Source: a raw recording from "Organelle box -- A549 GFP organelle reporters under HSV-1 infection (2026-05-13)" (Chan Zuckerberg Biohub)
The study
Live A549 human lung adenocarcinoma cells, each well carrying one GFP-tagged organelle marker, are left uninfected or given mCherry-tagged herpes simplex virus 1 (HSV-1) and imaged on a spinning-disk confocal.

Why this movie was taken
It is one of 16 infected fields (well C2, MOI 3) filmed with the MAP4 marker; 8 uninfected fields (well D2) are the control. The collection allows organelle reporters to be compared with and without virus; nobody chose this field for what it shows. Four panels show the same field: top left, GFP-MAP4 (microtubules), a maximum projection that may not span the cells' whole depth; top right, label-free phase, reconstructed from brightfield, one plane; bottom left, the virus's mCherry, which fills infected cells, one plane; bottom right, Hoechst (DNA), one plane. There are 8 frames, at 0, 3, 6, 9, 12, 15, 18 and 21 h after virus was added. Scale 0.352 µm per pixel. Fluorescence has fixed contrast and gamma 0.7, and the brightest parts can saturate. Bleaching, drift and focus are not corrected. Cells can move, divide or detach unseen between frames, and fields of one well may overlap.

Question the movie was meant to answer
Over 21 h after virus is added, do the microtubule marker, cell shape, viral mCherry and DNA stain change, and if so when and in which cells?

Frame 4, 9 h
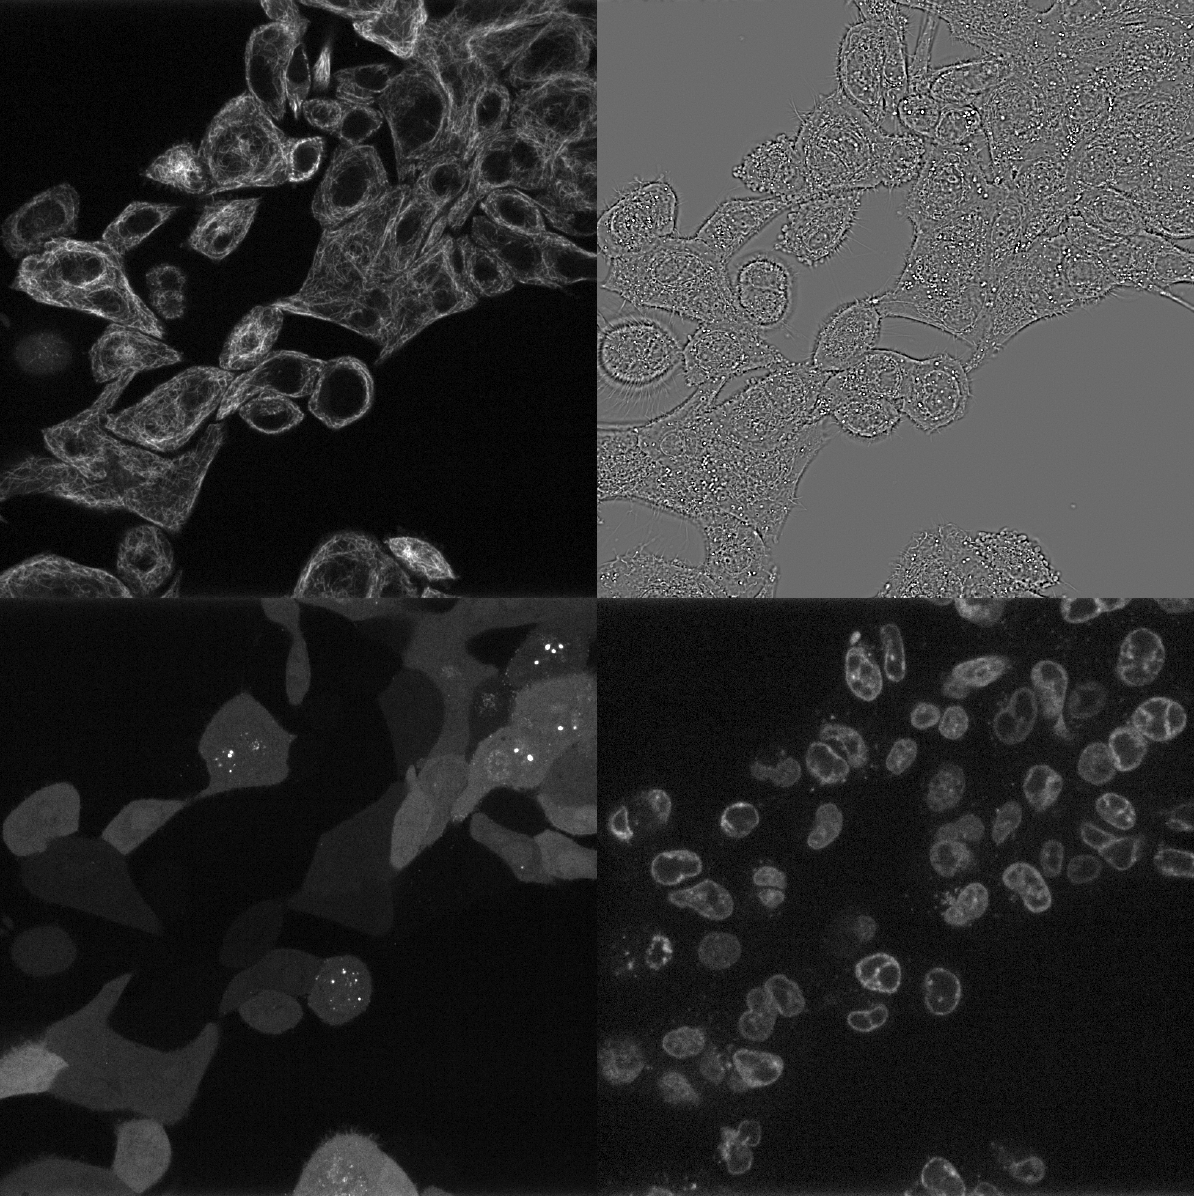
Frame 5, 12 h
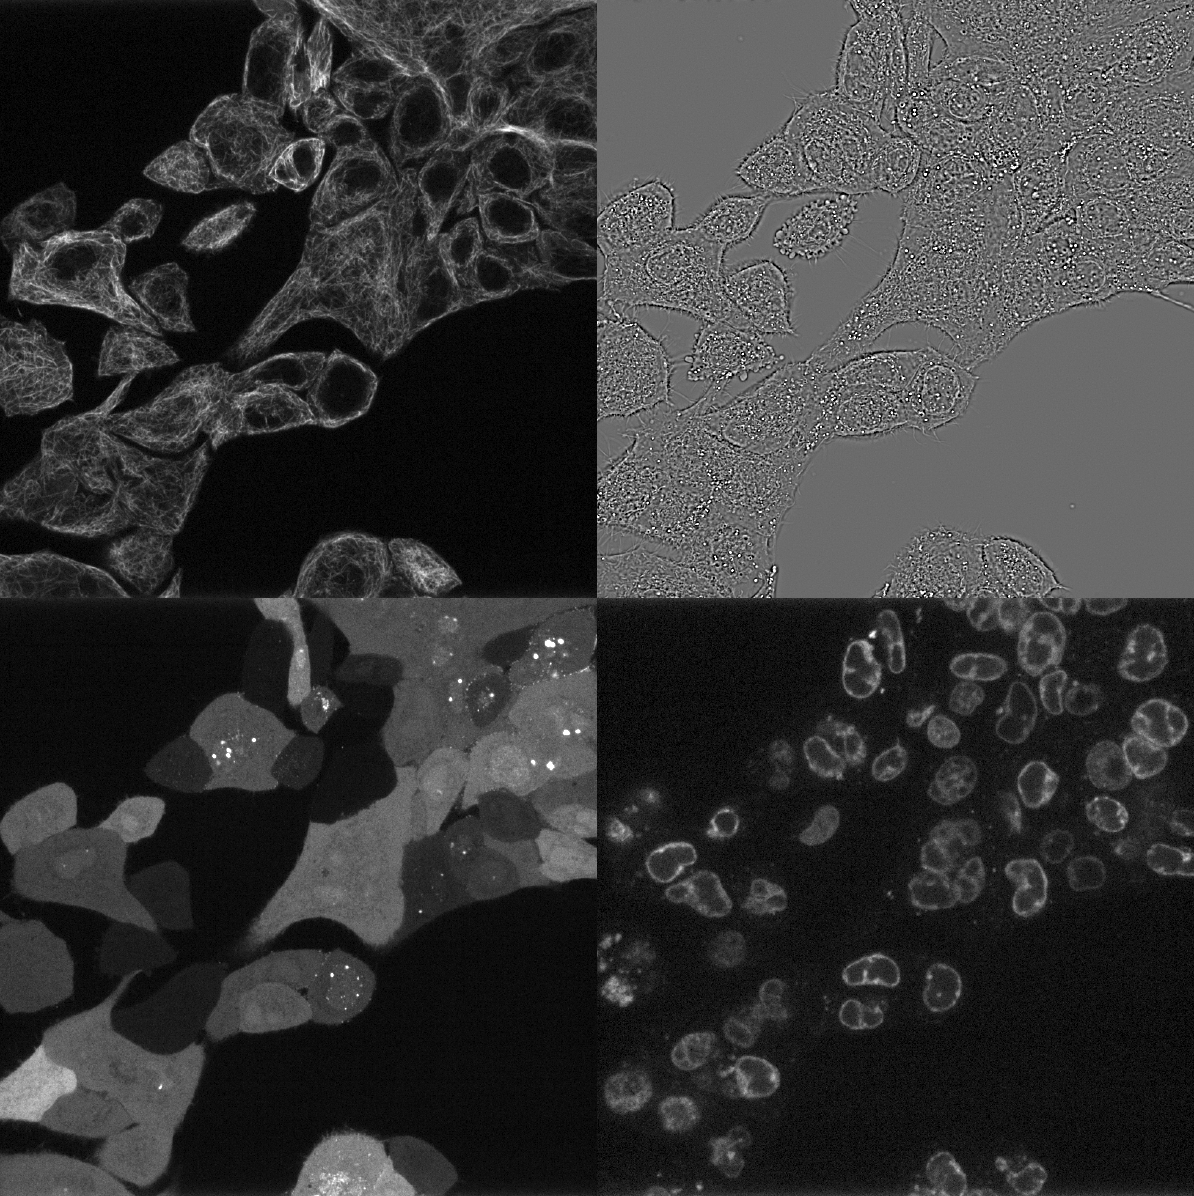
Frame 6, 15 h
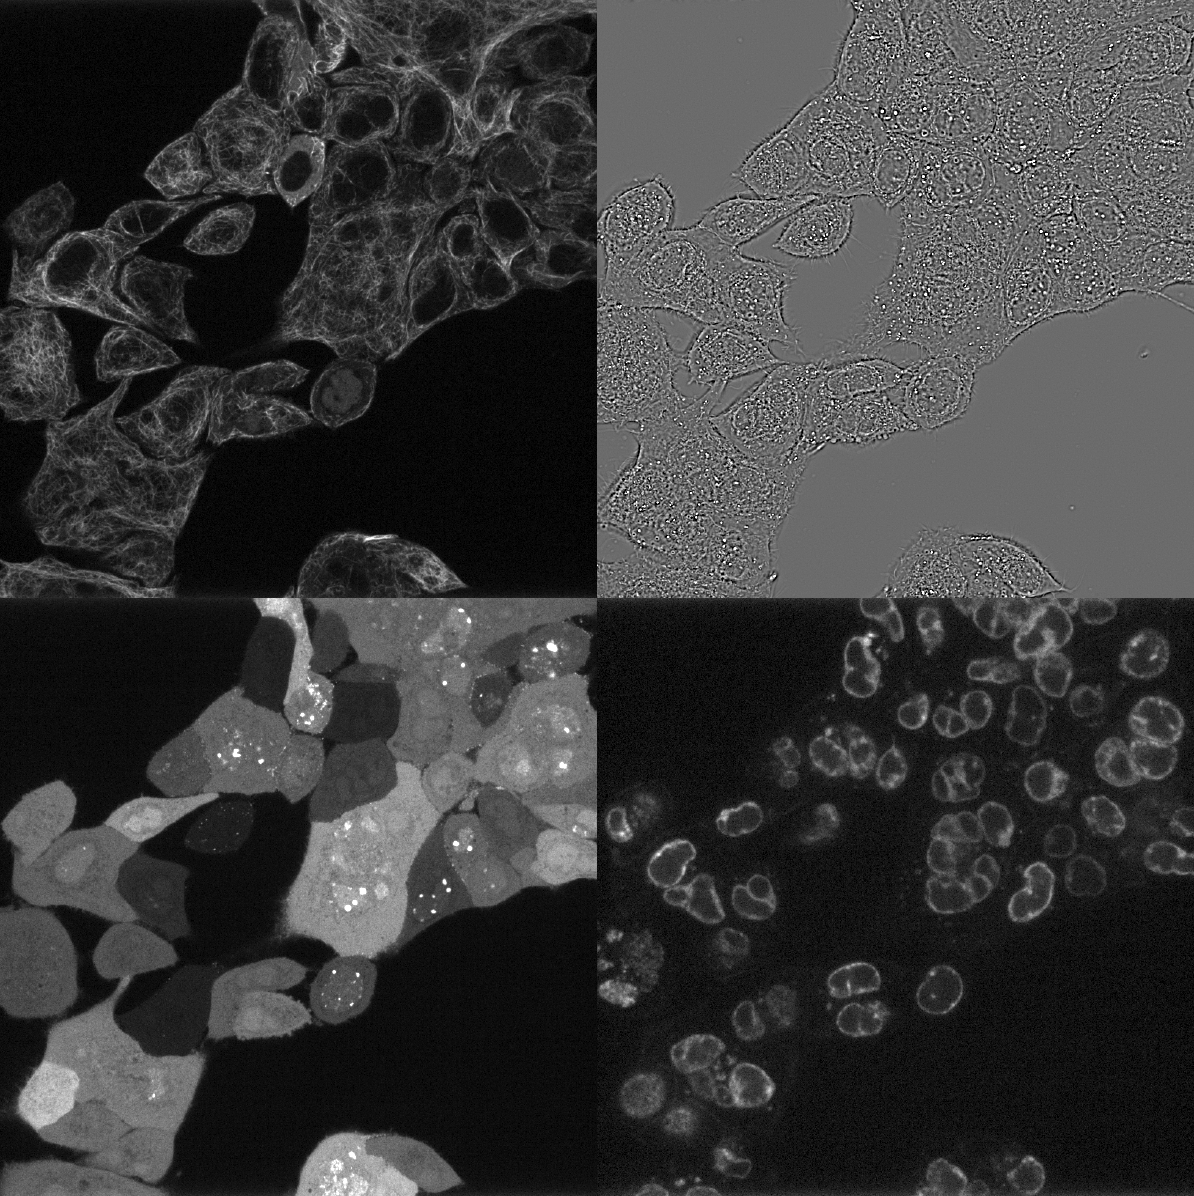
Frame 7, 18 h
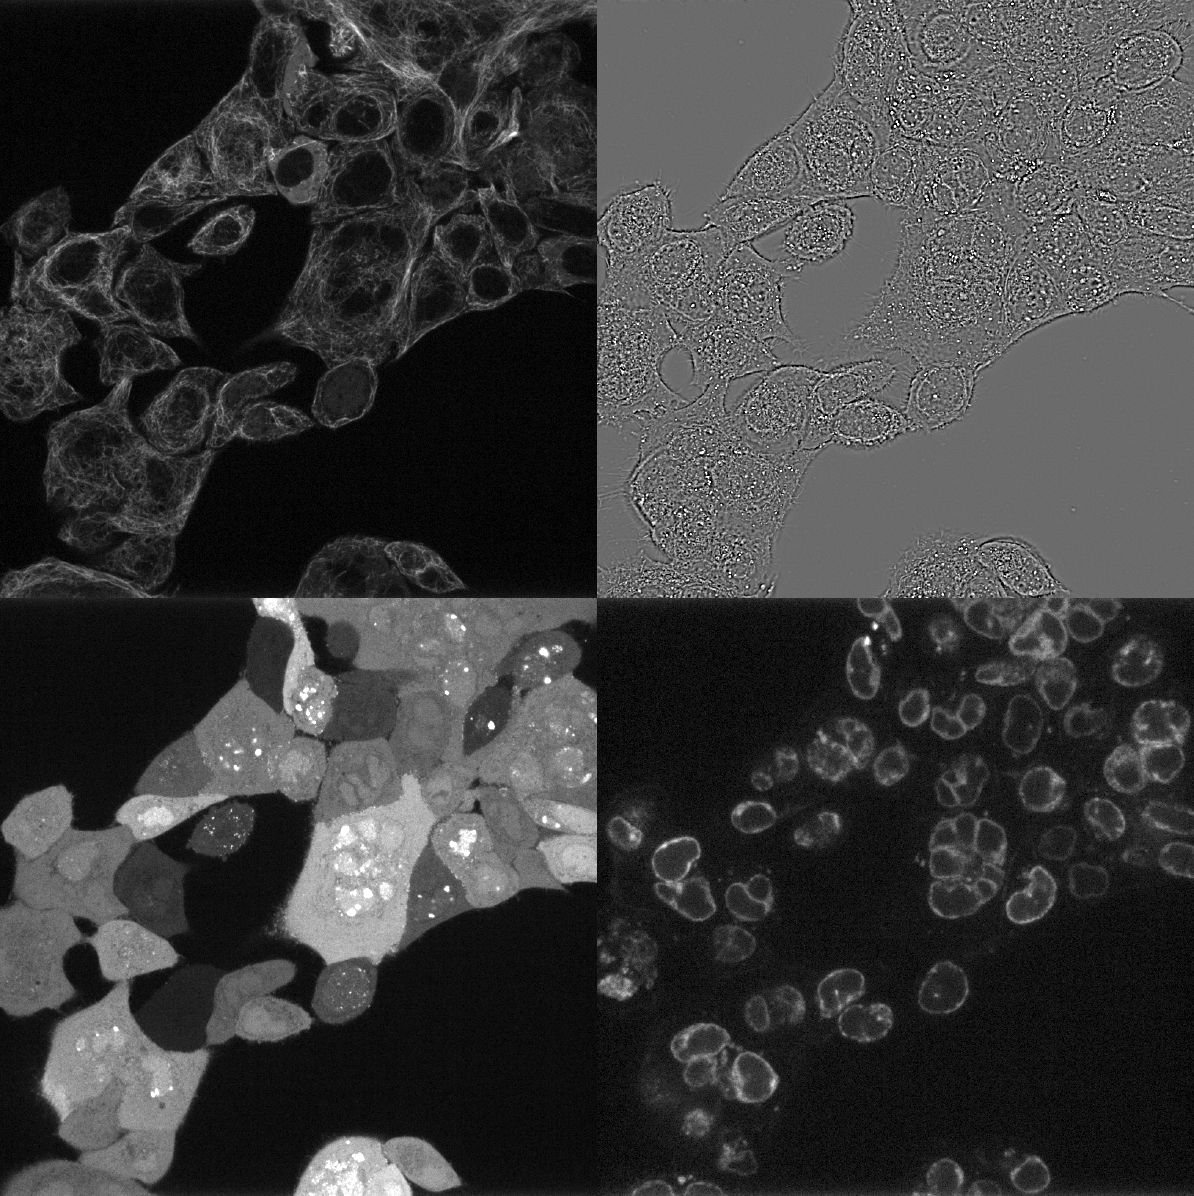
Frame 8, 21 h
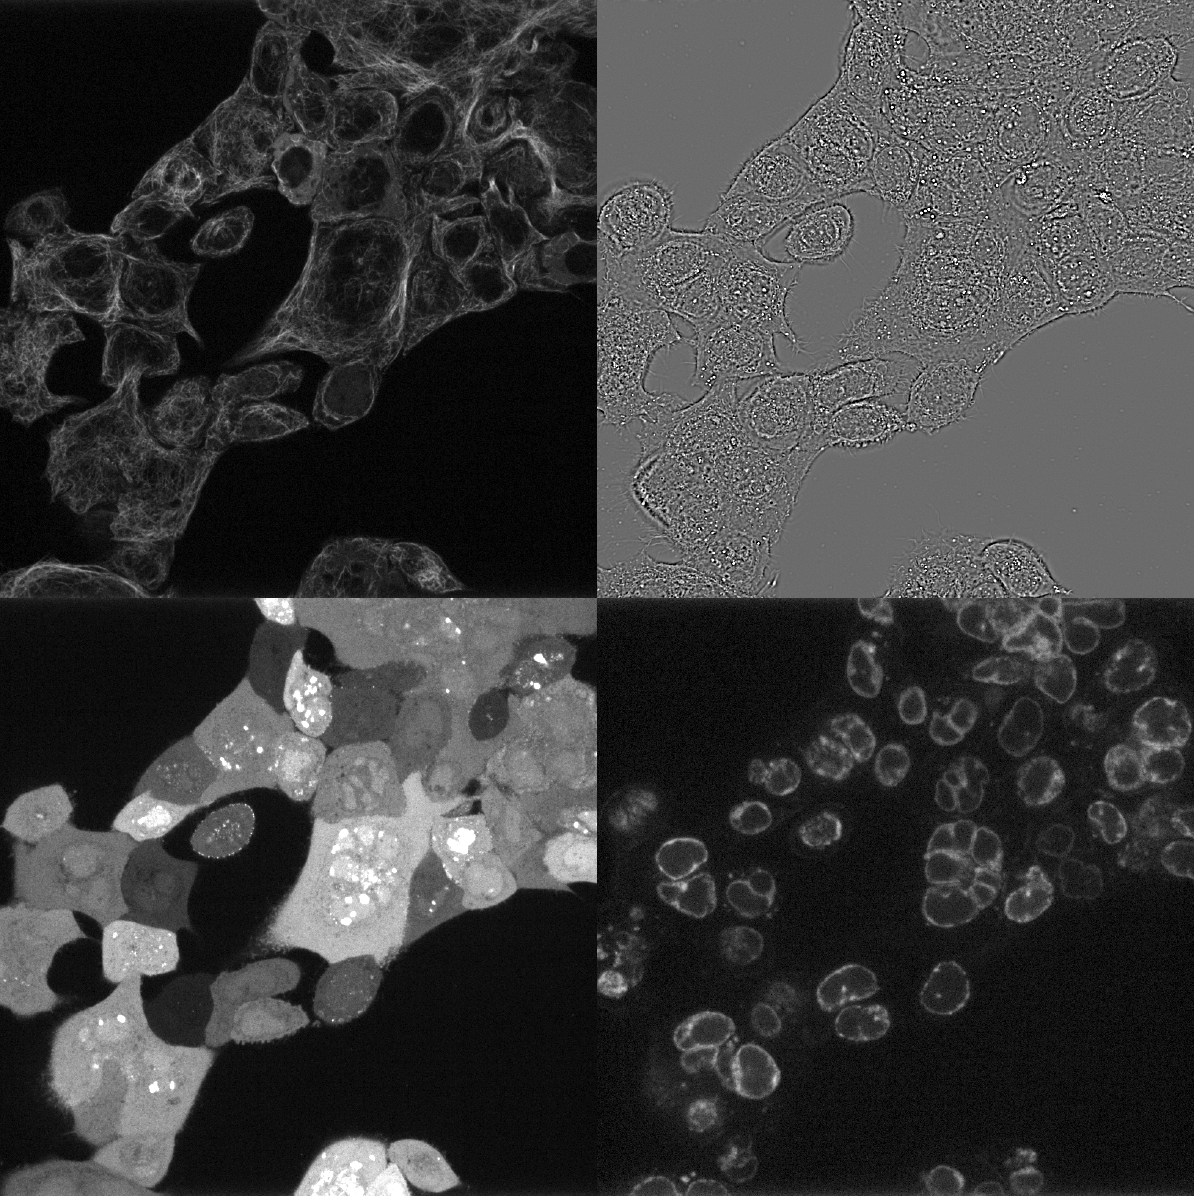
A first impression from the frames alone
Microtubule loss takes two forms: diffuse MAP4 reaches the nuclear area in one cell but stays out of it in another. Seen: in the chain-end cell the peripheral MAP4 ring thins and diffuse GFP fills the area inside the Hoechst rim from 15 h. In the island-edge cell smooth cytoplasmic MAP4 replaces filaments while the nucleus stays dark. The brightest syncytium keeps filaments, so reporter amount does not predict loss. Established: HSV-1 ICP0 disperses microtubules in Vero cells, and the virus is known to weaken the lamina. Inference: depolymerisation and loss of the nuclear barrier may be separate late events, with free MAP4 acting as an accidental leak sensor. Signal from above the nucleus in the maximum projection could mimic nuclear entry.

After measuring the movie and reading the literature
Microtubule protein MAP4 appears in some herpes-infected nuclei
In herpes-infected lung cells a microtubule-binding protein normally kept outside the nucleus came to fill some nuclei between 12 and 21 h (10 of 12 nuclei picked by eye brightened), while a few other cells turned diffuse around a nucleus that was still dark; why is untested.

Tests this claim needs but lacks come first: GFP z-slices, a nuclear-import reporter, untagged MAP4, a check for GFP fragments, and the same disk measure on control nuclei. What follows is what the pixels show without them.

MAP4 binds microtubules and is normally excluded from the interphase nucleus. In two uninfected fields interphase nuclei look dark apart from crossing filaments; cells with smooth GFP were mitotic.

In the main infected field the chain-end nucleus goes from 15 at 12 h to 99 at 15 h, then 50 by 21 h. The signal dips at the Hoechst rim and anti-correlates with Hoechst. The island-edge cell instead turns smooth in the cytoplasm (203) around a nucleus at 31. Both looks reported are therefore there. The chain-end cell keeps a filament ring, so its microtubules are reduced, not lost.

Of 12 nuclei picked by eye in four infected fields, 10 brightened at least 1.5-fold, two of them weakly or with filament contamination. All fields are one well. Most filled nuclei are no brighter than control nuclei seen under filaments; smoothness and the rise within one nucleus set them apart.

The proposed two separate forms are only weakly supported. Of 3 measured cells with smooth cytoplasm and dark nucleus, 2 had brightening nuclei at the last frame (31 to 47, 23 to 40) and 1 stayed flat. Timing could explain much of the difference. Still, two nuclei filled while filaments were intact, so nuclear entry need not wait for complete depolymerisation.

Whether this is a leak is open. Of 4 filled nuclei compared with their cytoplasm, 2 exceeded it, one of them only at 15 h, and 2 did not. In one fused cell, nuclei reached 92 and 31 in a cytoplasm at 51, but both rose and they were at different stages of infection; in a three-nucleus cell all looked filled.

Could the projection have made this? For the chain-end nucleus it is unlikely, because signal above the nucleus should not dip at the chromatin rim. For the others it was not tested. Thickness differences also blur every nucleus-to-cytoplasm ratio. Frames 3 h apart hide the order of events, and several cells filling between 12 and 15 h leaves a shared stress possible.

The nearest opened paper reports dilated nuclear pores at 12-16 h in HSV-1 infection; microtubule damage is also known. What remains new is a live view of MAP4 in infected nuclei, not a proven mechanism. Only open-access passages were searched.

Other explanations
- One path differing only in timing (about 45% as an account of the two looks). For: 2 of 3 dark-nucleus cells were rising by 21 h, and the edge cell turned mCherry-positive later. Against: chain-end and C_2_4 395 filled while still filamentous, so the order is not fixed.
- Passive leak through an impaired envelope or dilated pores (about 45% as the mechanism). For: published late pore dilation; 2 of 4 compared nuclei stayed below cytoplasm, as a leak allows. Against: 2 of 4 went above it, although unequal thickness in a projection makes that approximate.
- GFP-bearing fragment small enough to diffuse in (about 20%). Not testable here.
- Regulated import, lost export or nuclear binding of intact MAP4 (about 30%). Not testable here.
- Projected signal from above or below the nucleus (about 8% for chain-end, about 20% for the rest). Against, for chain-end only: dip at the rim and anti-correlation.
- Bleed-through (under 3%): nuclei with mCherry 438-687 stay low in GFP; the slight rise of the edge nucleus does coincide with its highest mCherry.
- Experiment-wide stress at one time (about 10%): several cells in different fields fill in the same 12-15 h interval. Two C_2_4 nuclei fill only at 21 h.
- Post-mitotic trapping (under 5%): Hoechst rims look continuous, but frames are 3 h apart.
Mechanism figures overlap because the causes can act together.

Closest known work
Nearest opened: PMC6584977 (passages). HSV-1 dilates nuclear pores and impairs the envelope, helped by Us3, at 12-16 h in Vero cells. Same: timing and a plausible route. Differs: electron microscopy, and no cytoplasmic protein followed into nuclei in the passages read. Left as new: live GFP-MAP4 appearing in infected nuclei.
- PMC2882321 (passages): ICP0 bundles and disperses microtubules in Vero cells. Differs: fixed alpha-tubulin in globular bodies; no nuclear filling in the passages read.
- PMC7948757 (passages): live SiR-tubulin in HFF cells, MTOC loss and juxtanuclear bundling. Differs: no nuclear accumulation in the passages read.
- PMC9190298 (passages): tubulin in uninfected tumour nuclei after mitosis. Differs: no infection.
- PMC12818678 (passages): softened HSV-1 nuclei with low-density replication compartments. Context.
- PMC9327678 (abstract only): PABPC1 relocates to the nucleus in HSV-1 infection, so host-protein nuclear relocation is a known kind of event.

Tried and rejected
- Automatic nuclear/ring GFP classifier: it found chain-end, but filaments over nuclei gave false hits. With the loose criterion it returned 19 infected and 12 control hits, so it does not separate infected from control by count; the difference rests on viewing the hits.
- Automatic diffuse-cytoplasm detection: mostly control cells, and it missed the visible edge cell.
- Mask-shift contrast: gave -5 in place and its best value 8 px away, because the bright ring dominates it; it went against the reading and was replaced by the correlation test.
- Masks for the edge cell merged neighbours; fixed disks used instead.
- In a check the disk position was re-chosen per frame, so those rises are rough.
- A check was refused (search allowance used up).

